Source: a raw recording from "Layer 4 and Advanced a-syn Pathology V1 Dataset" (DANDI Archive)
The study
Alpha-synuclein preformed fibrils, which seed Lewy-like aggregates, were injected into mouse primary visual cortex (V1), and neuronal calcium was imaged there in vivo: in layer 4 (Scnn1a-Cre:GCaMP8s mice, 3-6 months after injection) and at an advanced stage of pathology (Thy1-jRGECO1a mice, 11-13 months).

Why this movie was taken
It is one of many runs collected to follow neuronal activity; this is a spontaneous run, 11 months after injection, in a live Thy1-jRGECO1a mouse. The file does not say whether it received fibrils or was a control. Two-photon imaging shows jRGECO1a, a red calcium indicator in excitatory neurons that brightens when they fire; it does not label aggregates. Left: fluorescence, fixed contrast. Right: same field, dF/F above each pixel's 30th percentile in this clip, 0% (black) to +61% (white); steady brightness and falls do not show, fine speckle is noise and embossed edges are tissue motion. Excerpt of raw frames 2105-2704 of 3000 at 10 Hz; four averaged per frame (0.4 s), 150 frames, 0-59.6 s. Frames were rigidly aligned and smoothed in space and time, so brief events are blurred. Scale and depth are not given; the picture may be rotated or mirrored.

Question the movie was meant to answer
What spontaneous calcium activity, if any, occurs in this V1 field, where, when and how synchronously?

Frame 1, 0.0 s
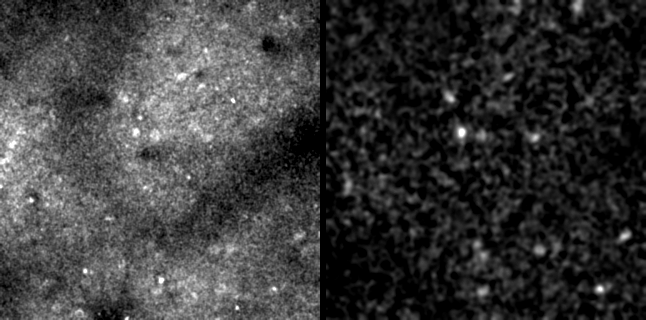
This field is a patch of visual cortex in a living mouse, where excitatory neurons carrying jRGECO1a are interwoven in a dense neuropil of dendrites and axons. When such a neuron fires, voltage-gated channels admit calcium, the indicator binds it and brightens within tens of milliseconds, then dims as pumps clear the calcium. In other Thy1-jRGECO1a mice half of the signal is lost in only about 0.11-0.18 s (PMC6181368), so after the smoothing here one short burst should last about a second or less. Blood carries no indicator, so the dark bands and holes are probably vessels or their shadows. The small, steadily bright puncta could be cross-cut dendrites, boutons or small cell bodies; in these mouse lines jRGECO1a also collects in lysosomes (PMC6181368), giving bright spots unrelated to firing.

The run asks how often these neurons fire without a stimulus, and whether they fire together. Alpha-synuclein aggregates could alter this by damaging synapses or changing excitability, but aggregates are unlabelled and this animal's treatment is unknown.

At the start the network is sparsely active. One compact structure left of centre stands strongly above its baseline, another does so near the lower right, and a handful of scattered spots are weakly raised, while most of the neuropil stays near baseline. Several sites are therefore elevated together without a field-wide event. A single frame cannot show whether they are rising or decaying, or whether they share a cell.

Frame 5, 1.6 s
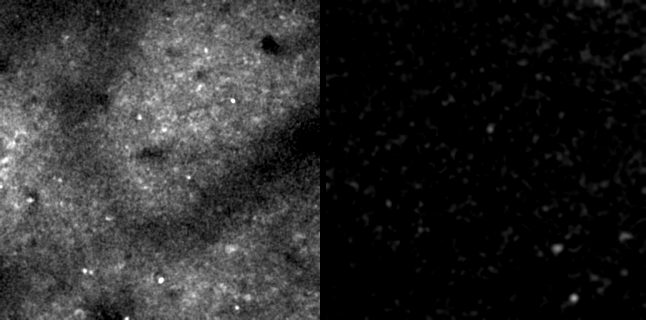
Activity dies down across the patch over this second while a few neurons or processes fire in its place. The strongest site, left of centre, falls steeply through 0.4 s and is near baseline by 1.2 s, and its neighbours above and to its right fade by 1.6 s, as expected when calcium is cleared after short bursts. Meanwhile three other sites strengthen: two near the lower right, already faint at 0.4 s and strongest around 0.8-1.2 s, and one near the centre from about 0.8 s.

The whole field also loses about 7% of its fluorescence between 0.4 and 1.6 s, leaving most of the neuropil at baseline. The upper-right vessel-like hole looks slightly larger as its surroundings dim, but the fine texture of the inactive tissue keeps its pattern, so a focus shift is not needed to explain the exchange. Calcium falling together in many fine axons and dendrites could cause the shared fall; a change in the amount of light-absorbing blood above them is the main alternative.

The sites turn over at different times, with no spreading wave.

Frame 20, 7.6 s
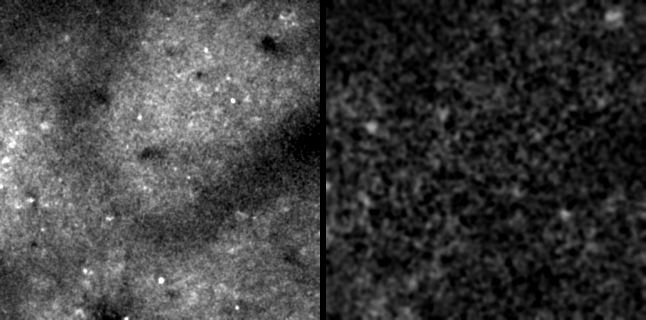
Compact firing in this patch looks sparse and uncoordinated, with few sites raised at any one time. One small structure right of centre stands out from about 2.8 s, at varying strength, until just before 7.6 s, with its clearest peaks near 3.2 and 6.8 s. That far outlasts the indicator's decay after a single burst, and the surrounding fixed texture stays steady, so the neuron or process probably fires repeatedly. A lower-left site is strong at 4.8 s and nearly gone by 5.6 s, as expected if pumps clear the calcium after one short burst.

By 7.6 s dF/F is weakly and diffusely raised across much of the field, after about two seconds of gradual brightening, while new compact sites appear at the upper right and left. The inactive tissue keeps its fine pattern through this rise, so displacement explains it poorly. Shared synaptic drive to many fine processes is a good candidate; in other work on mouse V1, neuropil signals rise and fall coherently over at least 200 micrometres (PMC5519560). Blood volume changes could also dim and brighten the field (PMC12119086), so this is not proof of synchronous firing.

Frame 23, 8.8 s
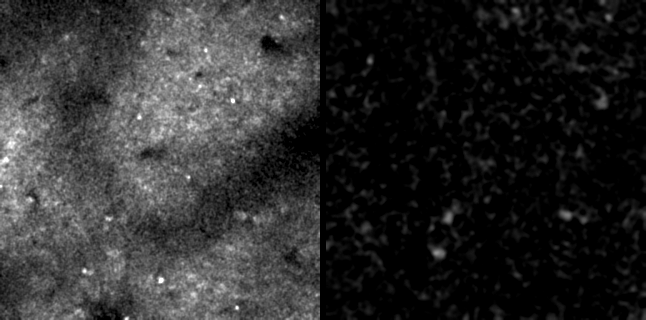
A field-wide elevation subsides over this second while a few neurons or processes fire short, staggered transients. The weak, diffuse signal holds to 8.0 s, fades by 8.4 s and is largely gone by 8.8 s, when the field has lost about 9% of its fluorescence. The upper-right vessel-like hole looks wider and a few weak puncta dim, but the fine texture of the inactive tissue hardly changes, so calcium clearance in the neuropil, or more light-absorbing blood, explains the fall better than a focus shift does.

Five compact sites are raised together at 8.0 s but then part ways. The left one nearly disappears by 8.4 s and the centre-left one by 8.8 s, while the upper-right one fades. The right-hand one peaks at 8.4 s instead. The lower-right site stays raised throughout, suggesting repeated firing. Two lower-left-of-centre sites emerge later, one strongest around 8.4 s and its neighbour at 8.8 s. These staggered timings argue against one tightly synchronous burst, although several sites were raised at the top of the diffuse rise.

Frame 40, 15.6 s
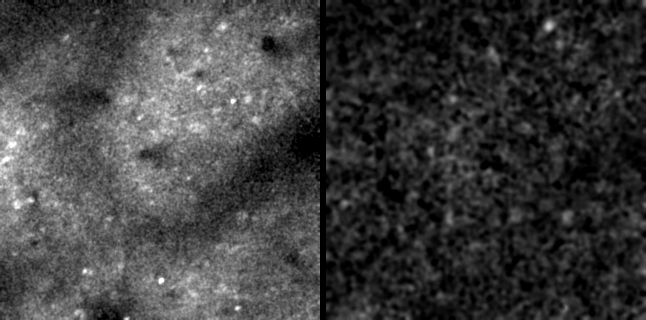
From about 12.4 to 13.6 s neurons in this patch give the best candidate so far for loosely shared activity. Roughly ten compact sites, several on the left and others toward the upper right, become raised over a weak diffuse rise, after a near-silent field at 11.6-12.0 s. Their onsets spread over about a second: two left-hand sites lead by 12.4-12.8 s and upper-right ones follow at 13.2-13.6 s. Most have faded by 14.4 s, as expected for calcium cleared after short bursts. The fixed puncta and the upper-right hole change little from 12.0 to 14.4 s, so focus shift explains this less well than firing. Common synaptic input could be the cause, but the staggered onsets argue against tight synchrony.

Earlier, one upper-left-of-centre site brightens at 9.6-10.0 s beside unchanged puncta and is gone by 11.2 s, probably an isolated transient, while two weaker ones come and go nearer the top. The lower-right site recurs weakly, and two upper-right sites are strong at 14.8-15.6 s.

At 15.6 s dF/F rises diffusely across most of the field, but the hole has shrunk and several fixed puncta have dimmed, so tissue displacement probably contributes; I would not call it network-wide firing.

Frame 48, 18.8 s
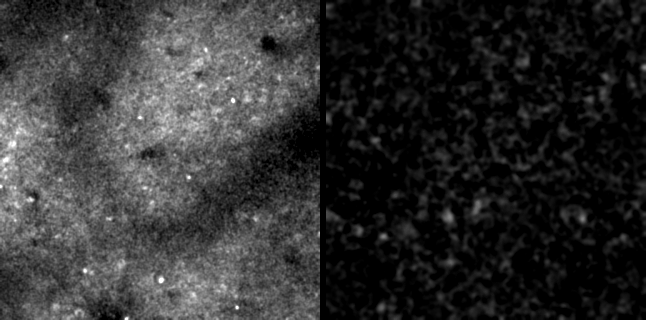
A few neurons or processes probably fire at staggered times here while the rest of the patch stays near baseline. The clearest site, just below and left of centre, is faint at 15.6 s, strong from 16.8 to 18.0 s, still raised at 18.4 s and fading by 18.8 s. That outlasts jRGECO1a's usual decay after one short burst, so repeated firing is likely. A lower-left neighbour appears at 17.2 s and lasts into 18.4 s, and another to its right appears by 18.4 s, so they overlap without a shared onset. The upper-right site is only halved at 16.0 s, when a site at the upper centre flashes briefly, and is gone by 16.4 s.

The diffuse rise of 15.6 s fades by 16.8 s as some fixed puncta vanish and another appears below centre, which favours displacement over neuropil calcium clearance. From 16.8 to 18.4 s the holes and most puncta are steadier, making firing more credible for the later sites, though a small focus drift could still prolong or end them.

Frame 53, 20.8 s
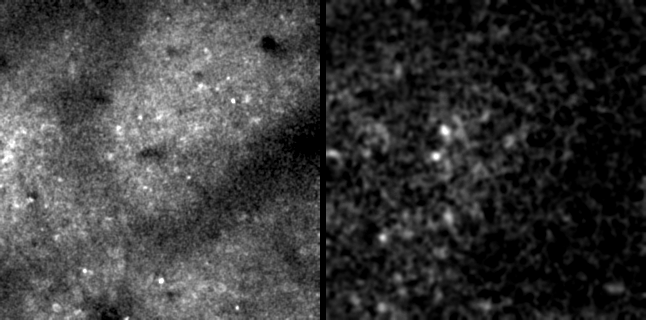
Neurons or processes in the left and central part of this patch probably become active over about a second, after a near-silent pause at 19.2-19.6 s. A site just right of centre leads, faint at 19.6 s, clear by 20.0-20.4 s and weak at 20.8 s. Two neighbours left of centre start weakly at 20.0 s and become the strongest sites by 20.8 s, so onsets are staggered rather than simultaneous. The site below and left of centre and a lower-left one, both raised at 18.8 s, dim and then rise again in place, as repeated firing would produce.

By 20.8 s a weak diffuse rise covers the left side while the right stays near baseline. Local synaptic drive to neuropil could do this. The upper-right hole holds its shape, but one fixed punctum below centre dims, others appear, and faint ring-like profiles, possibly cell bodies, emerge at the bottom. A small, perhaps tilted, focus shift could therefore contribute to both the sites and the one-sided rise.

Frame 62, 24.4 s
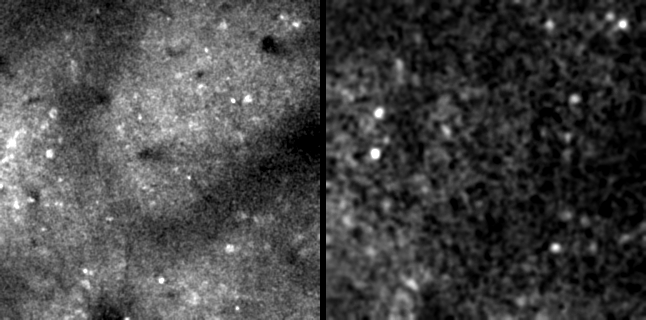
Several neurons or processes fire in turn here, ending in a rapid shared rise at 24.0-24.4 s. The upper of the two left-of-centre neighbours dims after 20.8 s, brightens again in place by 22.4 s, stays strong through 24.0 s and is weaker at 24.4 s. Repeated bursts would outpace calcium clearance in this way. Its lower neighbour fades by 22.0 s, so the two are not locked together. Sites near the centre and one at the top are clear at 22.0 s and gone by 23.2 s, when little else besides the upper neighbour is active. The inactive tissue changes its fine texture from about 21 to 23.6 s, so a small shift in focus may shape some of these sites.

Two compact left-hand sites then emerge by 24.0 s and become very strong by 24.4 s, as sites at the upper right, right, lower right and lower left also rise. Among the hundred most active sites, those raised at once go from 3 to 13 in 0.4 s. The fixed texture has returned to its usual pattern by then, so the rise is mainly calcium and common drive to separated cells is plausible. dF/F also rises diffusely on the left, as neuropil drive there would produce.

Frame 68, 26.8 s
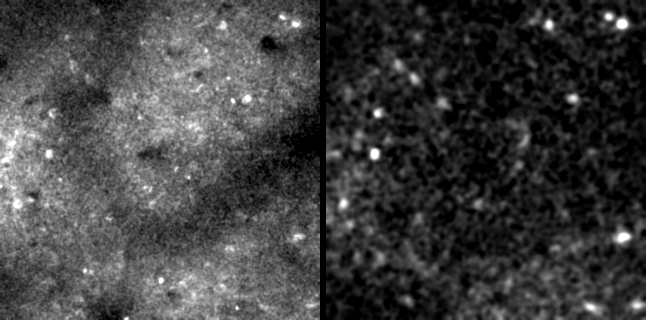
Many neurons or processes across the patch are now active in the same few seconds, which strengthens the reading of 24.4 s as the start of a shared episode. Of the hundred most active sites, 16 are raised at 24.8 s and 20 at 26.0 s, split between the left and right halves; independently timed sites would rarely exceed 13. The two left-hand sites stay very strong past 26 s, only the upper one dimming by 26.8 s, and the upper-right group persists and strengthens. jRGECO1a would fade over this time unless firing continued, so these cells probably fire in sustained trains.

Inside the episode the sites keep their own timing. One above centre is clear at 24.8-25.2 s and gone by 26.0 s, a plausible short transient. A right-hand site grows from modest at 25.2 s to very strong by 26.0 s, while its lower-left neighbour fades by 26.8 s. The activity is therefore a loose common rise, not one simultaneous burst.

The diffuse rise peaks on the left by 26 s and also covers the lower right. The fixed texture of inactive tissue holds its usual pattern, so displacement is a poor explanation; a common input or a change in arousal could drive cells and neuropil together.

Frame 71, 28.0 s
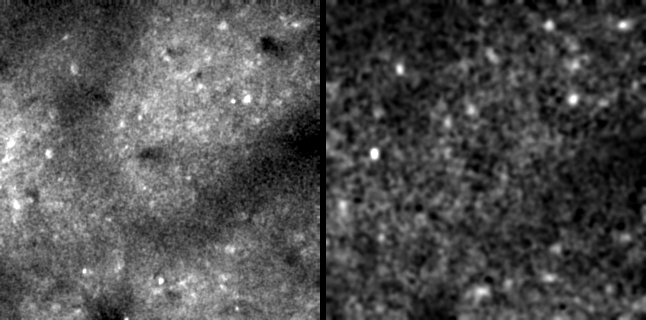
Neuropil across most of the patch brightens to its highest level so far, about 12% above its usual fluorescence, as the shared episode begins to thin out. Broad synaptic drive could do this, and so could less light-absorbing blood; the inactive tissue loses only a little of its fine texture, so a small displacement may add to the rise but is unlikely to make it.

The compact sites end at different times. The upper-right sites split: one at the top and one below it stay very strong to 28.0 s, while the left member of the top-right corner pair weakens from 27.2 s. Two sites near the bottom-right corner are strongest around 27.2 s and much weaker by 28.0 s, a plausible pair of bursts, and the right-edge site toward the bottom fades over the same time.

A third left-hand site, above the two that led this episode, brightens again and is strong at 28.0 s as the middle one stays weaker. The lowest of the three has stayed very strong for about four seconds, which points to sustained firing. A hook-shaped profile right of centre, perhaps a dendrite or the rim of a cell body, is clearest at 26.8-27.2 s and dissolves by 28.0 s.

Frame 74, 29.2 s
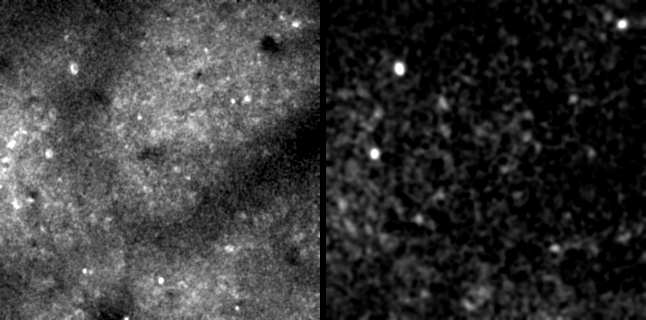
The neuropil falls back toward baseline while three compact sites stay strong, so the shared episode is breaking up into a few persistently active cells or processes. The diffuse elevation still covers the field at 28.4 s, wanes first on the right by 28.8 s and is nearly gone by 29.2 s, a fall of about 9% in fluorescence. The fixed texture stays close to its usual pattern, so falling neuropil calcium, or more blood in the light path, explains this better than a focus shift.

The three persistent sites are the lowest left-hand one, now strong for about five seconds, a separate left-hand site well above it, very strong by 28.8 s, and the larger top-right corner site. The middle left-hand site, which rose with the lowest one at 24 s, recovers only briefly at 28.8 s and is fading at 29.2 s. Persistence as the background falls fits sustained firing.

The upper-right site left of the corner disappears by 28.4 s, and a small lower-left site is clear at 28.4 s and much weaker by 29.2 s, a plausible short transient. These sites follow separate time courses.

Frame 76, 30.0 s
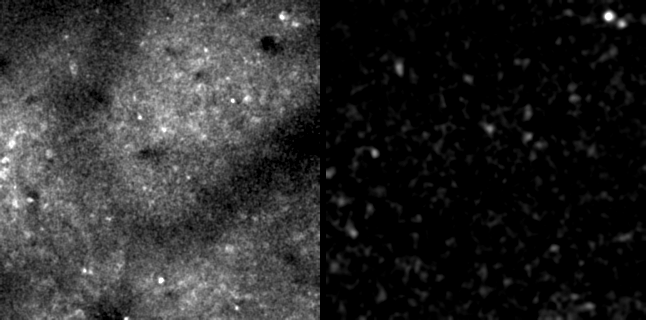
Two left-hand neurons or processes stop firing together here, ending about six seconds of raised signal at the lower one. Both are still strong at 29.6 s and weak by 30.0 s, a fall fast enough for jRGECO1a calcium clearance. They are the lowest and the uppermost of three left-hand sites: the lowest rose by 24.0 s, the uppermost joined more weakly by 24.4 s and became strong only in spells, and the middle one, which led with the lowest, is already gone by 29.6 s. Their shared end hints at common input being withdrawn, but the unequal histories argue against a single process.

In the top-right corner, the left member of the pair, active until about 27.6 s and then quiet, is faint at 29.2 s, clear by 29.6 s and strongest by 30.0 s as its neighbour dims. Both are visible at once, so these are two structures, not one that moved, and the resumption is probably new firing.

The remaining neuropil elevation disappears across the whole field. The upper-right hole and most fixed puncta hold steady, favouring calcium or blood-volume change, though the fine texture weakens slightly and a small focus shift may contribute.

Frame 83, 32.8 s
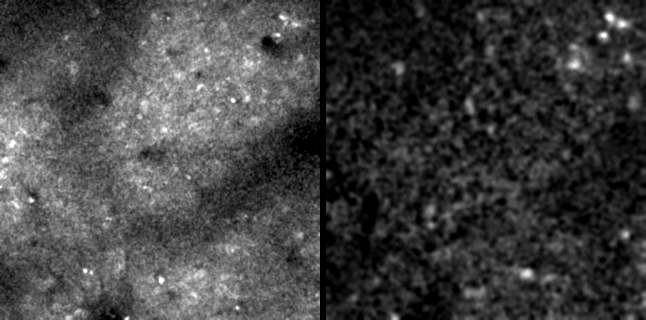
The patch passes through a trough as deep as that of 11.6 s, then brightens across almost the whole field, probably as neuropil activity returns. By 30.4-30.8 s, little beyond the top-right pair stands clearly above baseline. Each member of the pair dips briefly, then both are strong at 32.0-32.4 s, as renewed firing could produce.

The diffuse elevation is faint at 31.2 s and builds steadily to 32.8 s, a gain of about 16% from the trough. That is slower than one synchronous burst should rise with jRGECO1a; summed activity in many fine processes or a slow fall in light-absorbing blood would fit. The fixed texture stays close to its usual pattern, so displacement is not a good explanation.

A cluster of at least four sites below and beside the top-right pair strengthens from 32.4 s, one of them on the rim of the upper-right hole, probably a process beside the vessel. Their closeness and near-common onset suggest local shared drive. Elsewhere sites keep their own timing: one at the top, left of the pair, is strong at 32.0 s, weaker at 32.4 s and nearly gone by 32.8 s, while a bottom site right of centre stands out only at 32.8 s, arguing against tight field-wide synchrony.

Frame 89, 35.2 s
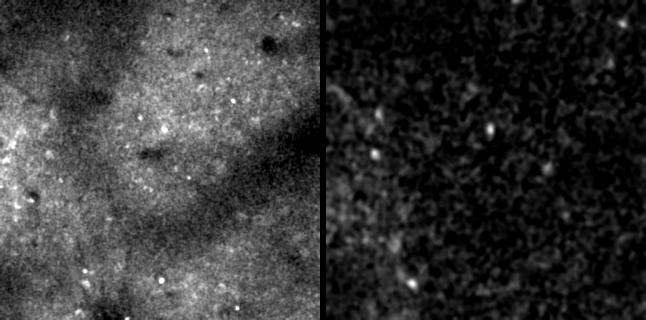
The clearest neuronal event here is a brief burst in one structure above and right of centre. It is clear by 33.6 s, strongest at 34.0 s and gone by 34.8 s, while neighbouring fixed puncta stay steady, as expected for calcium influx and clearance. An elongated segment left of centre follows nearly the same course, probably a stretch of dendrite. Their overlap could be shared drive or chance.

The upper-right sites, including the one on the rim of the hole, mostly fade by 34.4 s, ending the local cluster after about two seconds. The diffuse elevation also retreats, from most of the field to the centre and then the left by 35.2 s. The inactive tissue keeps its fine pattern, so this is probably neuropil activity or blood volume changing at different times in different places, not a tilted focus shift.

New compact sites appear from 34.8 s on the left, at the lower left and, by 35.2 s, near the centre. The two on the left are those that rose together near 24 s, now rising together again, which supports a common input or one parent cell. The central one sits where a brief transient was seen near 22 s, so it too is probably firing again.

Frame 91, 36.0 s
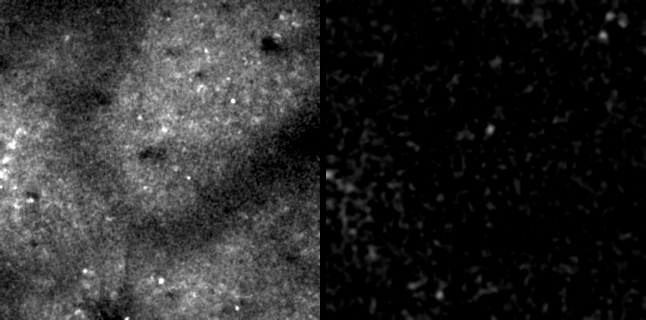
Several neurons or processes on the left finish short bursts here, leaving the patch almost silent. The left pair and the lower-left site, strong at 35.2 s, are weak by 35.6 s and essentially gone by 36.0 s, about as fast as jRGECO1a dims after smoothing when calcium is cleared. The lower-left structure fades in the raw fluorescence while a punctum beside it stays steady, which favours firing over displacement there. The central site keeps different timing, still strong at 35.6 s and weaker at 36.0 s, so these sites share no common end.

The left-hand neuropil loses its diffuse elevation over the same time, leaving a faint remnant at the left edge.

Three upper-right sites are raised weakly together by 36.0 s. One is the spot on the rim of the hole that brightened at 32.8 s. The fine texture of the inactive tissue does not change, so a process beside the vessel firing again is more likely than a focus shift, and the hole's flattened outline is probably just that process lighting its edge.

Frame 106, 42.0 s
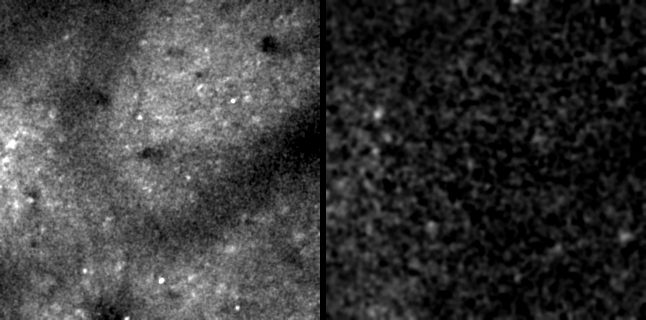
Neurons or processes in this patch probably fire one after another here, each for about a second, with no shared burst. A bottom site left of centre peaks by 36.8 s as the upper-right ones fade, a compact site right of centre is strong only at 38.0 s, and by 39.2 s the field is nearly silent.

Then a site at the upper centre is strong at 40.0 s, weak at 40.8 s and gone by 42.0 s, while a lower-right one is modest at 40.0 s and strongest at 40.8 s. The lower-right structure brightens and dims in raw fluorescence while the fixed puncta below it stay steady, making it the better candidate for calcium entry and clearance. The upper-centre site borders a small hole that darkens at the same time, so displacement could contribute there.

By 42.0 s weak dF/F covers most of the field, strongest on the left. Neuropil drive is possible, but a central punctum has vanished and others have dimmed since 36.0 s, again suggesting a focus shift.

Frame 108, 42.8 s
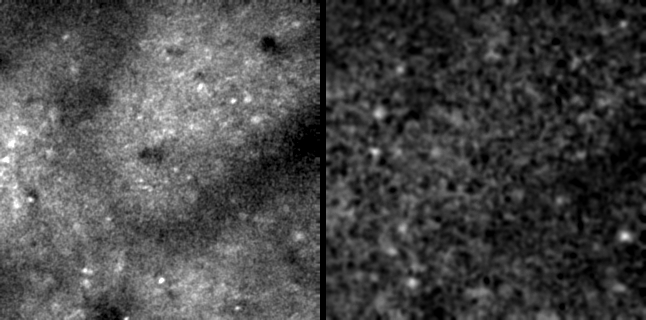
A few neurons or processes probably begin firing within about a second of each other here, although the tissue shifts during the interval. A left-hand site, already raised at 42.0 s, and a right-edge site toward the bottom, weaker then, are strong by 42.4 s and remain so at 42.8 s. The right-edge site is the one last strong near 26 s, not the lower-right site of 40.8 s. The left-hand site's lower neighbour rises with it; these are the same two sites that rose together near 24 and 35 s, so they probably share an input or a parent cell. A lower-left site appears at 42.4 s and strengthens, joined by two more just above it by 42.8 s. Meanwhile a site left of centre fades, so recruitment is partial and staggered.

The fine texture of the inactive tissue weakens from 42.0 s and most by 42.8 s, the central hole has broadened, and a punctum above it has dimmed, so a small displacement overlaps all of these onsets. The sites that return exactly where they were active before are the most credible as calcium. The later lower-left sites, and the diffuse rise spreading from the left across most of the field, are weaker evidence for shared neuropil drive.

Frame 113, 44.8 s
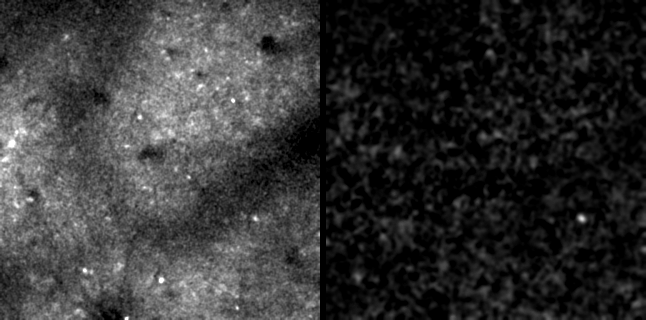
A few neurons or processes end short bursts here, leaving the patch almost silent around one late site. The right-edge structure falls by 43.2 s and is close to background by 43.6 s, in raw fluorescence too, while nearby puncta hold steady; that supports a calcium rise there. A lower-left site, clear at 42.8 s, is strongest at 43.2 s and fades slowly to background by 44.8 s, with a neighbour joining only at 43.6 s. The two left-hand sites dip together at 43.2-43.6 s and rise together again at 44.0-44.4 s, so this pair stays locked while the others keep separate timing.

The diffuse elevation peaks near 43.2 s, declines slowly to 44.4 s and then drops across the whole field by 44.8-45 s. The fine texture of the inactive tissue recovers only gradually over this time, so displacement probably contributes to the elevation, although neuropil calcium or blood volume may add to it.

The late site, below and right of centre, appears with a new sharp punctum at 44.4 s and persists at 44.8 s. A weaker signal at the same place was seen near 25 s, so it could be a cell firing again, or a structure entering focus.

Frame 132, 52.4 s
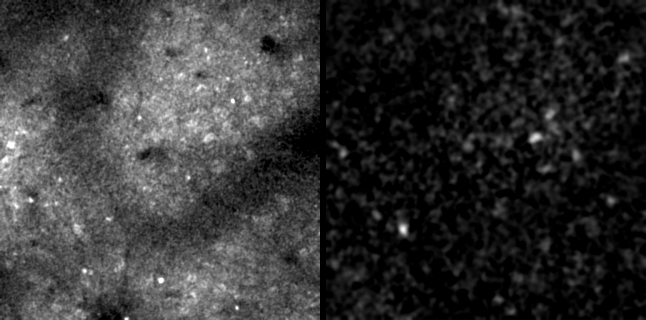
One neuron or process right of centre fires repeatedly here, giving the most convincing sustained activity so far. It builds from about 46.4 s, is clear at 47.2 s, very strong at 48.0-49.6 s and still raised, more weakly, at 50.0, 51.2 and 52.4 s. It is the structure that was active for several seconds near 3-7 s. It also brightens in raw fluorescence, while the upper-right hole and a fixed punctum just above it stay steady. One short burst would have cleared within a second, so calcium must keep entering, as in a prolonged train of spikes.

Around 49.6-50.0 s, neighbours above and below it, a left-hand site and others at the right edge and lower right are raised together over a weak diffuse rise. Most fade by 51.2 s with the fixed texture unchanged, so they are probably firing. Their number is no more than independently timed sites would reach, so shared input is possible but not shown.

The late site of 44.8 s is gone by 46.0 s along with its punctum. Two sites at the right edge near the bottom flash around 45.6-46.0 s, and one at the upper right is raised from 47.2 to 48.4 s. At 52.0-52.4 s the lower-left site that was strongest at 43.2 s brightens again, as a soft, broad profile in raw fluorescence, probably the same cell firing.

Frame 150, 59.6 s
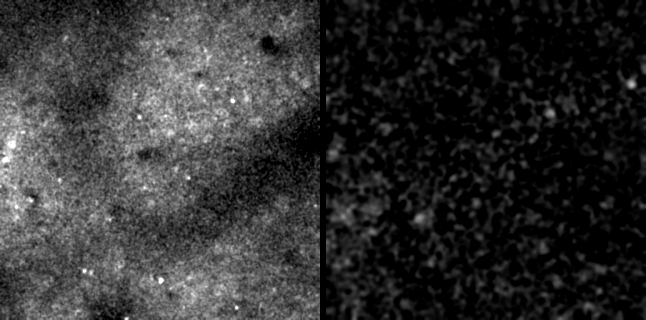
One neuron or process at the bottom, just right of centre, fires a strong burst here and then two weaker ones at intervals of about two seconds. It is very strong from 54.0 to 54.8 s in both dF/F and raw fluorescence, low by 55.6-56.0 s, raised again at 56.4-56.8 s, near baseline at 57.6 s, raised once more at 58.4 s and gone by 59.6 s. A bright punctum beside it stays steady, so calcium entry and clearance explain this better than displacement.

The lower-left profile from 52.4 s is gone by 53.6 s, consistent with a short burst. The sustained right-of-centre site dips, recovers modestly at 54.8-56.0 s and then fades, as renewed but weakening firing could produce. A lower-right site is raised near 55.2 and again near 58.4 s.

The field is nearly silent at 57.2 s apart from the fading bottom site, and a weak diffuse rise at 58.4 s shrinks to the lower left by 59.6 s. The fixed texture of the inactive tissue is unchanged through this rise, so displacement is unlikely to cause it; neuropil drive or blood volume could. The interval ends with sparse, staggered activity and no new shared episode.

